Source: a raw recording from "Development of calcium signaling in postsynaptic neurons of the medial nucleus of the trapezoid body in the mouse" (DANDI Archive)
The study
The authors image calcium in neurons of the medial nucleus of the trapezoid body (MNTB), an auditory brainstem relay, in slices from mice aged one day to three weeks, while giving transmitter receptor agonists or trains of electrical stimuli. The collection was made to compare calcium signalling through these receptors across ages, spanning hearing onset at about day 12.

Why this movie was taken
It is one of many recordings, here with NMDA (agonist of NMDA-type glutamate receptors) applied to a slice from a female mouse at postnatal day 7. Widefield fluorescence of GCaMP (brighter when calcium rises). Left: fluorescence, fixed contrast, not corrected for bleaching. Right: change from each pixel's level in the first 40 s, smoothed and roughly corrected for bleaching; dark grey is no change, black -8%, white +24%. Motion is not corrected: paired light and dark edges suggest tissue movement, slowly darkening cells may be bleaching, and horizontal bands or uniform shifts may be optical. 100 frames, about 6 s apart, 0 to 594.9 s; every second raw frame is shown, pixels binned 4x4. Drug times and doses, and the spatial scale, are not recorded. No structures are labelled; the view may be rotated or mirrored.

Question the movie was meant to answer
Does calcium fluorescence change during the NMDA recording, and if so when, where and for how long?

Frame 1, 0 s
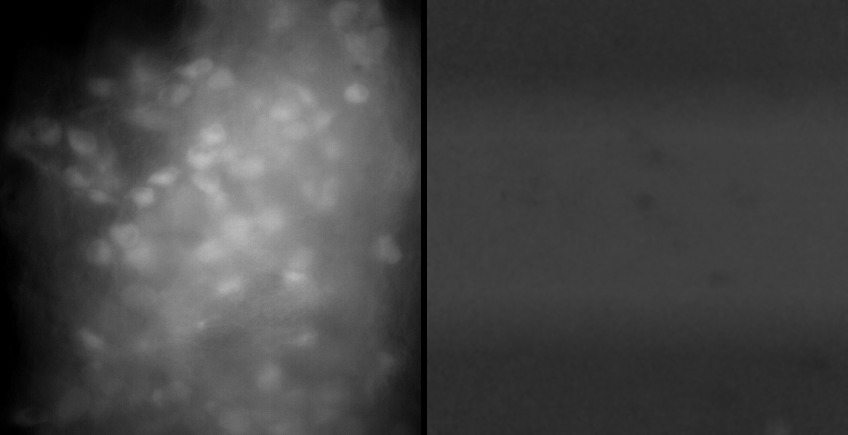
The MNTB neurons are at rest, before any clear NMDA response. Dozens of rounded, GCaMP-filled cell bodies, probably principal neurons, lie in a haze that likely comes from out-of-focus cells and neuropil. Their brightness mixes expression, depth and resting calcium, so a brighter cell is not necessarily a more active one.

In the intact brainstem, each principal neuron is driven mainly by one giant glutamatergic terminal, the calyx of Held, and sends glycinergic inhibition to other auditory nuclei. At postnatal day 7, before hearing onset, the calyx is still maturing, activity arises spontaneously in the cochlea, and NMDA receptors are known to be abundant. Slicing removes the cochlear drive. Bath NMDA opens these receptors directly, without needing transmitter release, although in rat pups the calyx itself also carries NMDA receptors, which reduce its release (PMC5541344). Magnesium blocks the postsynaptic pore near resting potential unless the cell depolarises. Calcium can then enter through the receptors themselves and through voltage-gated channels opened by depolarisation, and pumps, exchangers and stores must clear it.

The change map shows no cell-shaped rise. A few soma-sized spots sit slightly below their own 40 s average, perhaps small baseline calcium fluctuations, though slight movement could do the same. The broad horizontal bands cross tissue and empty margin alike, so they are probably optical.

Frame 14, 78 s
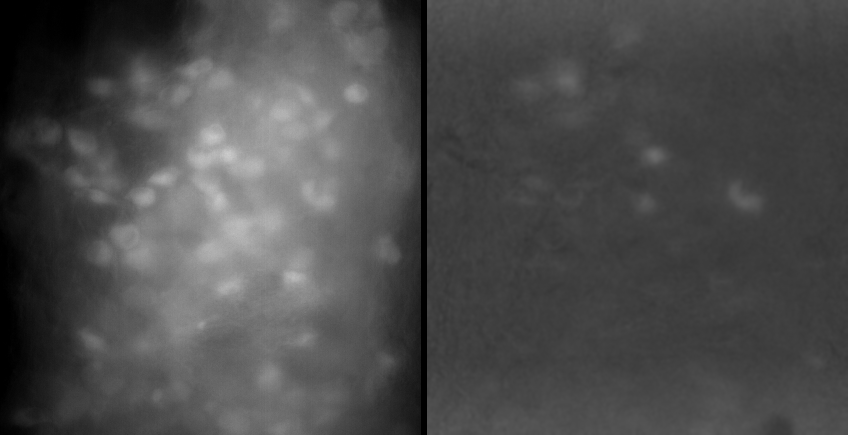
A small subset of MNTB neurons has gained calcium and is levelling off, while most neighbours stay near baseline. Soma-sized rises are faint by 36 s and grow over tens of seconds. The central pair and an upper cluster lead and flatten by about 60-75 s, only 2-4% above their surroundings. A crescent-shaped profile starts later, near 50 s, and reaches about 3% by 78 s; it is perhaps cytoplasm around a nucleus that excludes GCaMP, or two touching cells.

Several of these cells were the spots below average at 0 s, so those spots now look like the start of a slow climb rather than random fluctuation.

A slow rise to a plateau suggests steady calcium entry that clearance soon matches, rather than separate spike bursts, although brief ones could be missed at this sampling. NMDA arriving weakly, still limited by magnesium block, could do this, but the early, cell-by-cell start also fits drug-independent calcium loading in stressed cells. Slight tissue movement appears as fine paired edges, but the blob-like rises lack dark partners, favouring calcium.

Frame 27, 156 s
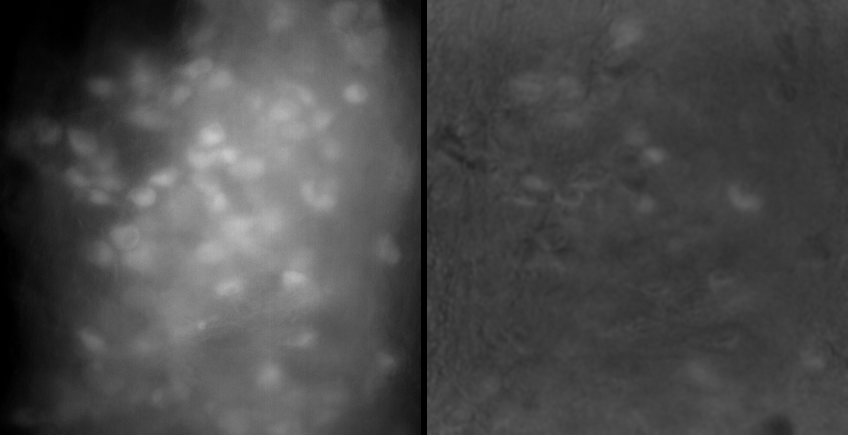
The early-responding MNTB neurons have stopped accumulating calcium, and the population as a whole still has not responded. The crescent-shaped profile and the weaker cell of the central pair hold their small rises almost unchanged to 156 s, the stronger cell sags only slightly, and the upper cluster loses about half of its rise. In most of these cells entry and clearance have probably come into balance, while clearance now wins in the upper cluster, although uneven bleaching could add to the decline.

A cell near the upper edge, creeping up since about a minute, reaches nearly 3% above its surroundings by 156 s, and a diffuse patch near the lower edge rises from about 80 s and flattens near 2% by 120 s. This staggered, cell-by-cell timing looks more like independent slow calcium drift than a shared agonist wave. Effective NMDA may not have arrived, or magnesium may still be limiting its receptors.

Paired light and dark edges also strengthen, especially around the lateral cell cluster, so the slice is shifting slowly. A small focus change could therefore contribute to the faint, blurred rises.

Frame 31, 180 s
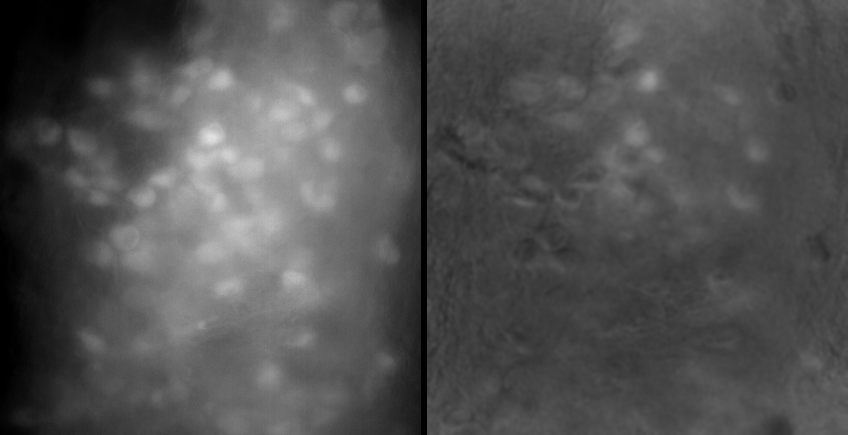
MNTB neurons are now being recruited one after another, the first change in this recording that looks like the start of an NMDA response. A previously quiet upper cell brightens faintly at 162 s and clearly by 168 s, reaching about 10% above baseline by 180 s. A bright central soma also starts near 162 s but climbs more gradually. An elongated lateral cell is faint at 162 s and clear by 168 s, then gains little beyond its brightening surroundings, and a rounder lateral cell rises only from 174 s. The crescent-shaped profile does not join in.

These rises take about 6-18 s, faster than the earlier drift. As NMDA reaches effective levels, depolarisation probably relieves magnesium block and opens voltage-gated channels, so each cell turns on at its own threshold. Depth, receptor number and excitability could all set the order.

Haze around the central somata also brightens by 174-180 s, suggesting neuropil or deeper cells are joining, though a slight field-wide lightening may contribute. Most lower cells remain near baseline.

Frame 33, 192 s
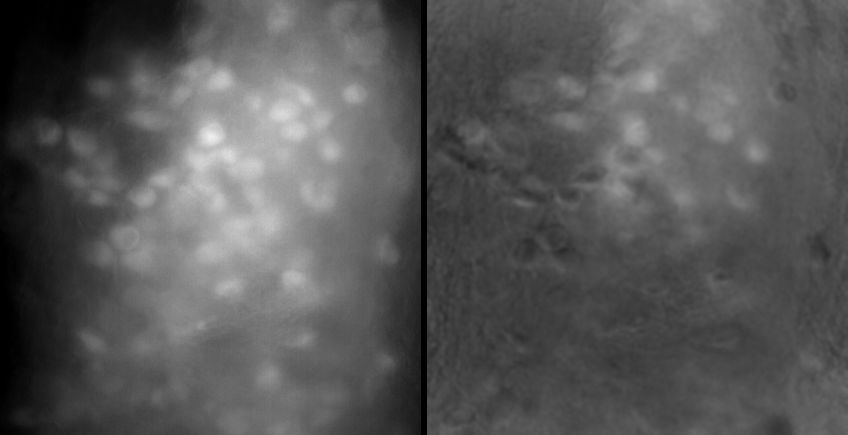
The NMDA response is spreading from scattered cells into a regional calcium rise. A previously quiet round neuron between the elongated and rounder lateral cells appears faintly at 186 s and clearly by 192 s, while the rounder cell and the central bright soma keep climbing. On the opposite flank, two somata of the cluster that drifted upward early and one outlying cell also begin to brighten clearly by 192 s. The first upper responder is still getting brighter overall, but it stands out about a quarter less from the surrounding haze than at 174 s. If the haze simply adds to its light, its own calcium has already peaked, perhaps because clearance or calcium-dependent NMDA receptor inactivation is limiting it.

Diffuse signal between the somata also grows, most toward the upper edge and around the central cluster. Because the lower tissue stays near baseline, this is not simply a field-wide lightening, which supports real recruitment of dendrites, neuropil or deeper cells. The uneven spread could reflect NMDA arriving from one side, or regional differences in excitability. The crescent-shaped profile still does not join, so its early rise probably was separate from this wave.

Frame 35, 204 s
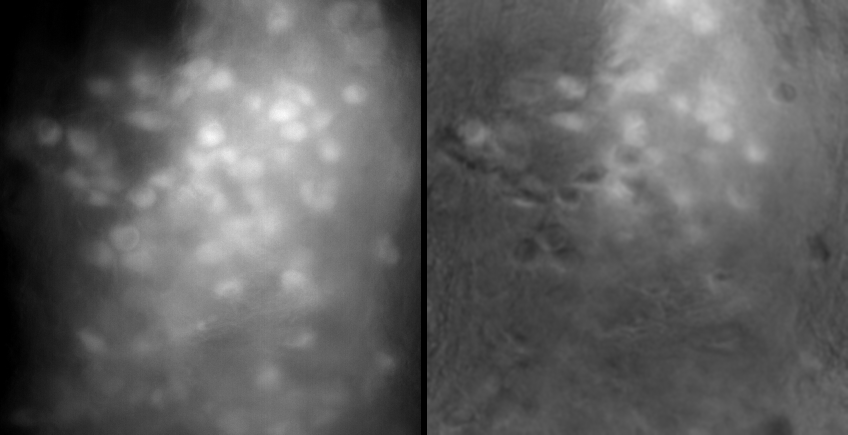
The calcium response is now strongest in the tissue near the upper edge, while the lower half stays closer to baseline. A soma at the edge and its neighbour, already rising by about 186 s, brighten steeply through 198 and 204 s, together with the haze around them, so dendrites, neuropil and deeper cells are probably loading with calcium too. Below them, a tight group of somata that emerged at about 186-192 s strengthens quickly to 204 s, as does a small neighbouring cell.

This lopsided growth favours NMDA arriving from the upper side, but central somata responded before the edge cells, so excitability or depth must also shape the order. Depolarised neurons could recruit others by releasing glutamate or raising extracellular potassium, though neither is measured here.

The bright central soma brightens only slowly now, and its lead over the surrounding haze has shrunk by about a quarter since 192 s, as the first upper responder's did before it. Its own entry may already be limited by clearance or receptor inactivation while the tissue around it catches up. The crescent-shaped profile still does not join.

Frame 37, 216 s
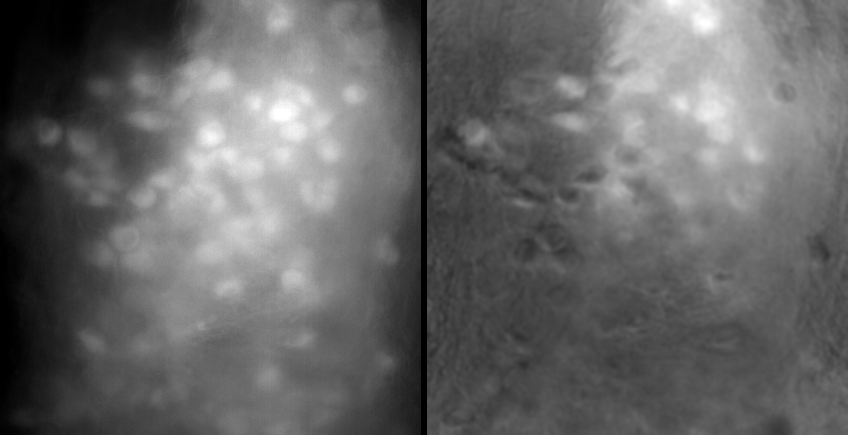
The upper MNTB is still loading calcium, and its response is deepening more than spreading. The tight group of somata and its small neighbour brighten steadily through 210 and 216 s. The edge somata strengthen too, and a soma just below the group, faint at 204 s, stands out by 216 s. The surrounding haze rises with them, probably from dendrites, neuropil and deeper cells.

The bright central soma and the first upper responder have nearly levelled off and are being submerged in this haze, standing out roughly half as much as at their best, whereas the rounder lateral cell keeps most of its lead. If the haze adds evenly, the earliest cells' own signals are falling while later ones climb. A shared rise in NMDA alone would not easily explain this; local drug arrival and cell-specific entry, clearance or receptor inactivation probably contribute.

One well-labelled soma on the flank looks dark only by comparison: it rises with the haze to about 8% above baseline, but never exceeds it. It therefore shows no clear response of its own, and the light over it is probably out-of-focus signal. The lower tissue rises by only 1-2%, so strong recruitment is still regional.

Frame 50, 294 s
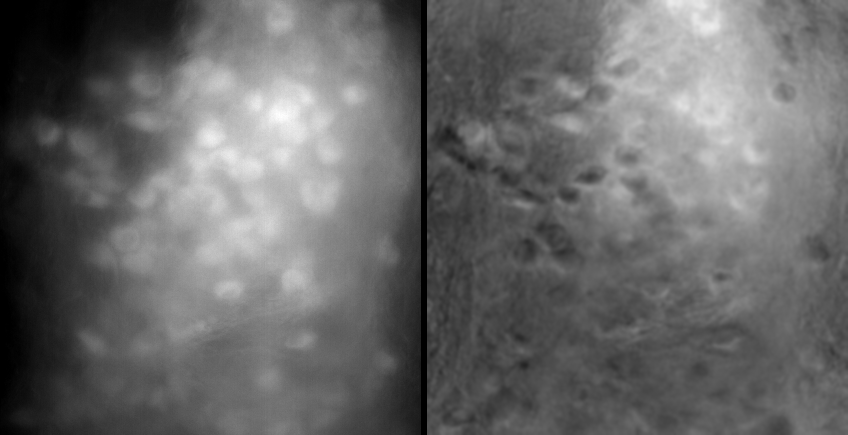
The MNTB response peaks and begins a slow, incomplete recovery. The edge soma and the tight group are brightest around 228-240 s, the lateral somata around 240-252 s, and the weaker signal at the lower border around 252 s; all then fade through 294 s. On the opposite flank, a few somata also peak at about 228-252 s, so the response is not confined to the main mass of cells. The decline is much slower than the rise: the upper tissue loses only about an eighth of its 16% rise by 294 s, so clearance probably only slightly exceeds continuing entry. Washout, receptor inactivation or both could explain this.

The haze fades less than the somata, so neuropil and deeper cells may be holding calcium longer. At the lower border, the hollow of the crescent followed earlier, either its dim interior or an adjoining soma, brightens past the haze between 216 and 240 s, so a late response occurs there even though the crescent itself hardly exceeds its surroundings.

As they dim, several somata become ring-like, perhaps as cytoplasm around a darker nucleus. Several bright cells bordering the response never rise with it and so look dark beside it. Somatic outlines begin to soften while the slice shifts slightly, so movement, focus change, bleaching or NMDA-induced swelling may contribute. The lower tissue carries only a faint, diffuse rise, perhaps scattered light, with no soma standing out.

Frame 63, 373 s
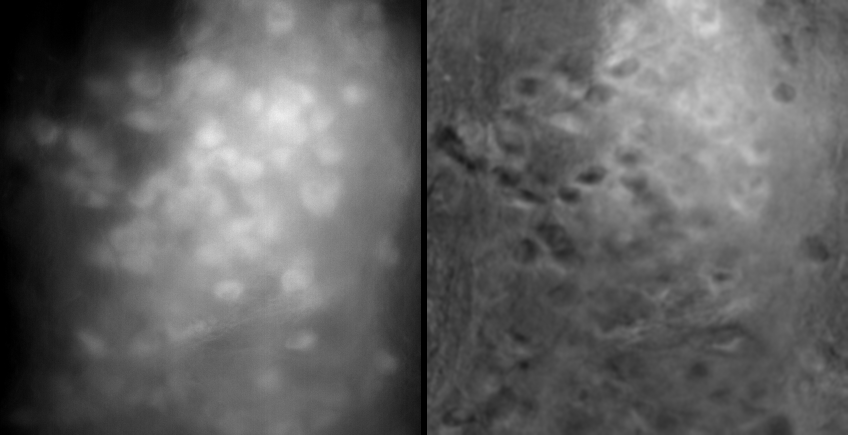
The MNTB keeps clearing calcium, but so slowly that the upper region retains about three quarters of its peak rise at 373 s, two minutes after it. The tight soma group and edge somata fade gradually without new peaks, and no further cells are clearly recruited. The elongated lateral cell and its rounder neighbour both remain more than 10% above baseline, though nearly merged with the haze around them.

The somata now barely exceed that haze, which fades less, so neuropil and deeper cells probably account for much of the remaining signal. Lingering NMDA, slow extrusion, or mitochondria releasing stored calcium could each sustain it. Bleaching would lower this signal rather than maintain it.

Rings and crescents, including the curved profile at the response's lower border, keep their outlines while somata soften further and the slice drifts slowly. Focus drift or swelling could shape this fine pattern, but blurring mainly redistributes light between cells and their surroundings, so it does not easily explain a broad regional excess. Well-labelled cells along the border slip slowly below their own baseline, as bleaching or defocus of bright somata would predict, and the lower tissue still shows no clear somatic response.

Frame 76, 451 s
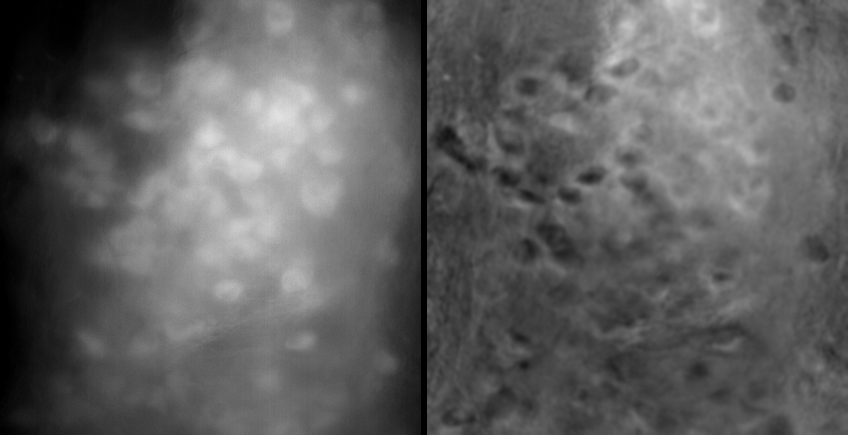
The MNTB's calcium signal keeps declining slowly, about three and a half minutes after the peak. The upper region falls from about 12% to 10% above baseline between 373 and 451 s, a slower loss than in the first minutes of recovery but a steady one, and no cell starts a new rise. The tight soma group now blends into the haze, with slightly darker centres in places, while an edge soma persists as a bright ring.

Clearance therefore still exceeds entry, though by less than before, for example if some NMDA lingers or mitochondria slowly return stored calcium. The lower tissue hardly changes over the same interval, so bleaching shared by the whole field does not account for the decline.

The fine pattern is a separate matter. Rings, curved profile and dark bordering cells keep their general layout, but the dark cells deepen, somata lose sharpness and the slice creeps sideways, all gradually. This favours continuing focus drift and bleaching of bright somata over calcium changes in individual cells, with swelling possible. The regional glow, by contrast, probably still reports raised calcium. The lower tissue still shows no clear somatic response.

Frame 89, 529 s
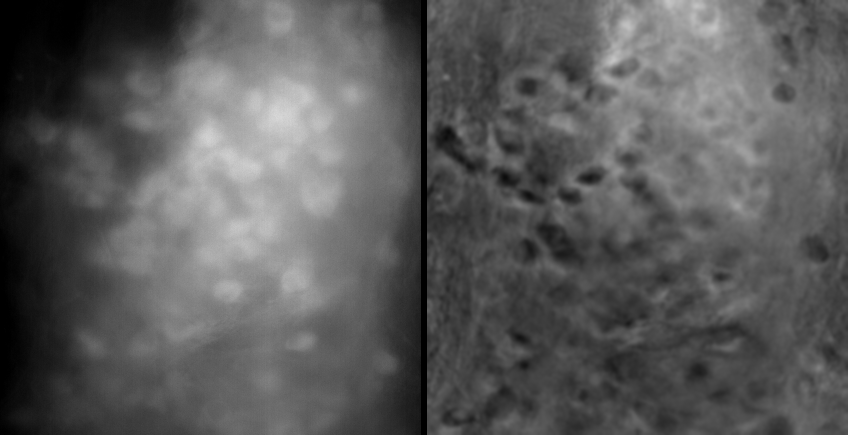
The MNTB shows no new calcium event between 451 and 529 s, but the recovery continues. The upper region slips from about 10% to 8.6% above baseline at nearly the same pace as before, and no soma starts another rise, so the neurons are neither being recruited again nor producing slow oscillations large enough to see at this sampling. Part of this loss is probably bleaching, because the lower tissue now dims too, more slowly.

The edge ring, the curved profile and the dark bordering cells keep their layout while the dark cells deepen further and the slice goes on drifting. Gradual focus drift, with bleaching of well-labelled somata, fits this better than a single lasting step, and swelling cannot be excluded.

Residual calcium in neuropil and deeper cells remains the likeliest source of the glow: it is confined to the region that responded, and blurring would not add light to a whole region. The onset and peak of the NMDA response are well supported, and no end has been reached. The lower tissue still shows no clear somatic response.

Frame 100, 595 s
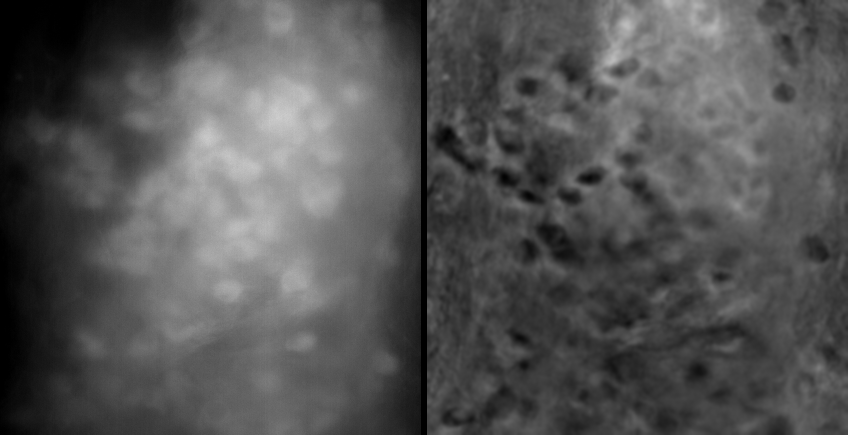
The MNTB ends the recording without another calcium response: from 529 to 595 s no soma turns on, and the upper region keeps declining to roughly 7% above baseline, nearly half of its peak rise. Brief darkenings at 553 and 583 s affect cells and empty margin together and then reverse, so they are optical rather than neuronal.

The lower tissue dims over the same minute at more than half the rate, so bleaching probably contributes to this last decline. The edge ring, the curved profile and the dark bordering cells persist while outlines go on softening and the slice drifts, which fits gradual focus drift; the regional glow itself fits slow calcium clearance in neuropil and deeper cells.

Overall, the upper neurons show a staggered calcium rise from about 162 s, peaking around 228-252 s, then a recovery only about half complete at the end. NMDA receptor entry, amplified by voltage-gated channels, is the likely cause, but without drug timing or a blocker this remains inference. The lower tissue never shows a clear somatic response; poor drug access, health, depth or receptor differences could explain that.

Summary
MNTB principal neurons relay calyx of Held input as glycinergic inhibition. Bath NMDA acts without needing calyx release; once depolarisation relieves magnesium block, calcium can enter through NMDA receptors and voltage-gated channels until clearance catches up.

A few somata drifted upward by 2-4% from about 36 s, then mostly plateaued. From 162 s, neurons were recruited one by one: a cell high in the field and a central soma, then lateral somata. By 186-204 s the rise had become regional, involving the haze between somata, probably neuropil and deeper cells, and a few somata on the opposite flank. It was strongest toward the upper edge, peaking around 228-240 s there and up to 252 s farther away. The earliest cells kept brightening until about 220 s, but lost their lead over the haze from 174-198 s.

Recovery was slow and incomplete: the upper region, about 16% above baseline at its peak, was near 12% at 373 s and 7% at the end. Somata meanwhile softened and the slice drifted gradually. The lower tissue showed only a weak, diffuse rise, with no clear somatic response.

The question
Mostly answered. Calcium fluorescence does rise: onset is clear at 162-168 s, recruitment runs through 174-216 s, and peaks fall around 228-252 s. The 180 and 216 s frames show it best, because separate somata brighten in raw fluorescence as well as in the change map. The response occupies the upper region and some cells on both flanks; the rise shrinks to 2-4% in the lowest tissue, perhaps scattered light.

It lasts beyond the recording. The regional rise falls to half only at about 560-580 s, more than five minutes after the peak, and remains in fluorescence not corrected for bleaching; blur alone would not readily add light to a whole region. Fine rings and dark cells are less trustworthy, because drift, defocus and bleaching can make them. Attribution to NMDA remains an inference without drug timing or a blocker, but four other recordings of the study (three NMDA, one AMPA) also rise at about 140-190 s, which fits agonist applied at a similar point in each.

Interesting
1. Neurons respond out of step: the earliest cells level off and sink into the haze while others climb. This could reflect drug arrival, or differences in receptors, excitability and clearance; NMDA receptors can be inhibited by the calcium they admit, as in hippocampal neurons (PMC4731592). The staggered onset is well supported. A true fall in the early cells is moderately supported, because widefield haze adds to every soma. Repeated applications with a tracer dye, with and without tetrodotoxin and in low magnesium, imaged in optical sections, would show whether the order belongs to the cells.

2. Somata soften gradually from about the peak to the end, and well-labelled non-responders darken. NMDA can swell neurons in slices (PMC8536653), but dark somata also develop in an AMPA recording and in other NMDA recordings, and this slice drifts throughout, so focus drift and bleaching are more likely. Confidence in swelling is low. Z-stacks with a calcium-insensitive dye, with and without an NMDA receptor blocker, would separate these.

3. Some somata gained calcium slowly before the main wave, and others never clearly responded. Isolated early risers also appear in other recordings here, including the AMPA one, so they are probably not an effect of NMDA. They may mark differences in health, maturity or spontaneous activity. Confidence is moderate. Longer baselines, viability dye and patch recordings from both groups could test it.

